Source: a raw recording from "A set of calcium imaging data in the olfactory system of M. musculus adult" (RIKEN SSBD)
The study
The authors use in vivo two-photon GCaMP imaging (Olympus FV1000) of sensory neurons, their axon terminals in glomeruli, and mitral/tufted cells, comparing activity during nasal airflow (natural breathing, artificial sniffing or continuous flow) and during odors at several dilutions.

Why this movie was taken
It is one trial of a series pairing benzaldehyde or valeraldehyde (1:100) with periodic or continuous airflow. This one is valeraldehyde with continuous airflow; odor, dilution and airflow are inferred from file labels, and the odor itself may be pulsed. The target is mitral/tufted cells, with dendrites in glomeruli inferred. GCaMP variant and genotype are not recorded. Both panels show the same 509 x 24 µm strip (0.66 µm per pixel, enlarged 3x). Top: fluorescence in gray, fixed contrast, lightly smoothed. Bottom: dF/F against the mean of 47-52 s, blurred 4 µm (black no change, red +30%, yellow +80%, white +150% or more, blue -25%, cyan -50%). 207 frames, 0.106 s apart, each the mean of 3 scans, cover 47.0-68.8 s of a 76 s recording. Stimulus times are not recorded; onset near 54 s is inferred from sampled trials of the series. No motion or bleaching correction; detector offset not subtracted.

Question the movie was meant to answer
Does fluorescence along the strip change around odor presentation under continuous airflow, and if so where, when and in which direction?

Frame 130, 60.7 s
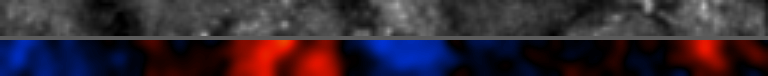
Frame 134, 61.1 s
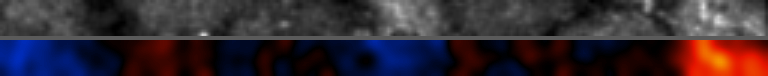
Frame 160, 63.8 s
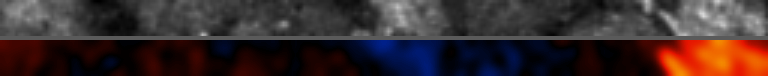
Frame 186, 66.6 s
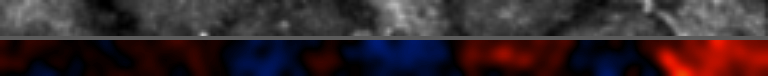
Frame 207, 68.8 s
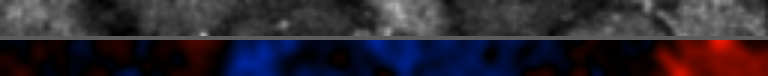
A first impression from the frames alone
A second, smooth response starts only after the pulse train has cleared and decays roughly exponentially over seconds. Frames: after ten volleys the territory falls to reference (60.8-60.9 s), then climbs without the 0.6 s rhythm to about 77% at 61.6 s. It is near 42% at 63.8 s, 20% at 66.6 s and 15% at 68.8 s. Notes: a repeat valeraldehyde trial shows it and two benzaldehyde trials do not. Inference: those values give a decay constant of about 3.5-4 s until 66.6 s, then a slower residue. GCaMP clearance between volleys took only a few tenths of a second, so a slow drive must persist, such as odorant leaving mucus or tubing. The silent gap is hard to explain if odorant simply lingers, because drive should then be highest just after the last pulse. A second odor arrival, an offset response, or rebound after brief inhibition are all open.

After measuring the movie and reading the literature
Glomerulus pauses after odor, then responds again
After ten odor pulses, one patch of the mouse olfactory bulb loses its odor response for about one sniff and then, in four of six trials, responds again for many seconds, smoothly in steady airflow and rhythmically in pulsed airflow; leftover odorant is the likeliest cause but was not tested.

What cannot be tested comes first: there is no valve record, odor sensor, odor-free control or sensory-axon recording, so the cause is inferred. All six trials appear to be one field, hence one territory in one animal.

The first reader's observation is real. In movie 37 ten pulses end with a peak at 60.23 s. The signal reaches baseline at 60.75-60.86 s, then forms a smooth hump of 73% at 61.6 s that decays with a constant near 4.2 s; a slower residue is not needed. Lateral motion, splicing and overall brightness do not explain it, and frame averaging and blur pass the 0.6 s pulses unharmed.

A strong second response occurs in 4 of 6 trials: both valeraldehyde-continuous trials, smoothly, and both periodic trials, sniff by sniff. It is absent in 2 of 2 benzaldehyde-continuous trials. It is therefore neither inherently smooth nor exclusive to valeraldehyde. In valeraldehyde-periodic trial 39, peaks go from 77% to 3% for one sniff and then reach 91-102%. Two neighbouring territories keep their airflow rhythm through that sniff, so airflow had not stopped. Benzaldehyde-periodic trial 36 is less clean: two territories keep the rhythm and two mostly lose it.

The gap is modest. In 37 it adds only about 0.3 s to an ordinary cycle, and an airflow-sensitive neighbour also misses a beat in 37 and 38. A dip clearly below the trial's own pre-odor range is seen in 3 of 6 trials, not in 37; in the periodic trials the missed sniff looks like a clean-air sniff. Brief suppression is therefore one possibility, not a finding.

I favour leftover odorant or slowly ending receptor drive (about 0.5). Post-odor peaks arrive later in the sniff than odor peaks in 2 of 2 periodic trials, by 0.11 and 0.06 s, while a reference territory barely moves, as a weaker stimulus would give. Against this, the later peaks in 39 are larger than the late odor peaks, the delay shrinks with time, and benzaldehyde-continuous trials show nothing. The phase also lies nearer to clean air, which keeps an increased airflow response open. A delayed second arrival of odor is open too.

The link between the 4 s decay and clearance is weakened: periodic trials decline with constants near 30 and 13 s, so adaptation or flow-dependent wash-out must matter.

The nearest paper I opened, PMC13066794, reports long post-odor activity in mouse glomeruli, but anticorrelated with the odor response. Slow return and OFF responses are also known. The one-sniff loss and airflow-shaped return were not found in print, but the probable source paper was unreadable and may plot these trials.

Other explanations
1. Lasting increase in the airflow (mechanosensory) response after odor, about 0.15. For: in 39 the rhythm amplitude here is about 15% before odor and 34% after; in 2 of 2 periodic trials the post-odor phase is nearer the pre-odor phase (0.041 and 0.030 s away) than the odor phase (0.114 and 0.064 s). Against: 0 of 2 benzaldehyde-continuous trials return; weaker odor predicts the same phase. Untested: odor-free control.

2. Airflow switching in continuous trials (pulsed in the odor epoch, then steady), about 0.12 as sole cause. For: in 37 and 38 territory A misses its beat and steps up at about 61.2-61.3 s, near the second rise. Against: 39 has gap and return with A's rhythm unbroken; 34 and 33 share the flow label without return.

3. Second or delayed odor arrival (a puff, or odor trapped in the line reaching the nose after one nearly clean sniff), about 0.12. For: in 2 of 2 periodic trials the missed sniff looks like clean air. Against: in 36 territories B and G still respond in that sniff (138% and 67%); no return in 0 of 2 benzaldehyde-continuous trials. Untested: delivery record.

4. Bulb-generated OFF or rebound response without odor, about 0.08. For: 3 of 4 continuous trials dip first. But 2 of those 3 (34, 33) dip without a return, and 37 returns without a measurable dip, which speaks against rebound; so does sniff-locking for over 7 s in 39 and 36.

5. Motion, bleaching, display or splice artefact, about 0.01.

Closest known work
NEAREST OPENED: PMC13066794 (passages): two-photon M/T dendrite imaging of mouse glomeruli; activity persists many seconds after odor. Differs: 5 s odors in awake mice, OFF responses anticorrelated with ON responses; here the same ON territory returns. Left as possibly new: a roughly one-sniff loss of response followed by a return that takes the form of the airflow, in one territory.

PMC8059884 (opened): glutamate onto M/T dendrites can return slowly to baseline after odor offset, so a persisting sensory drive is known. No gap in the passages read.

PMC3578271 (opened): OFF responses in 2% of responding glomerular regions and 3% of juxtaglomerular cells. Differs: no ON train, gap and return.

PMC3027679 (opened): in rat bulb, pulsed airflow imposes a rhythm and continuous airflow does not. No post-odor gap in the passages read.

PMC13116878 (opened): cites airflow responses in about half of glomeruli.

PMC6597857 (opened): inhalation-linked M/T dynamics; no post-odor gap in the passages read.

PMC3761593 (odor afterimage; title seen only as a reference): not open, unread.

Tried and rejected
Lateral motion and spliced frames: rejected. Global brightness change: rejected. Valeraldehyde-only effect: rejected as stated, since periodic benzaldehyde trial 36 has a gap and second response here (32, 71, 78, 84% peaks). Airflow pause as sole cause: disfavoured by 39 only. Post-odor suppression as a general explanation of the gap: withdrawn after the recheck, because against each trial's own pre-odor range it is clear in 3 of 6. Separate neurites in the second phase: spatial correlation 0.92-0.95 with the first; an oblique process at the left edge is relatively brighter in 37 but not 38, so not claimed. Two-component decay: not supported. Literature on odor delivery kinetics: search limit reached, so unchecked.

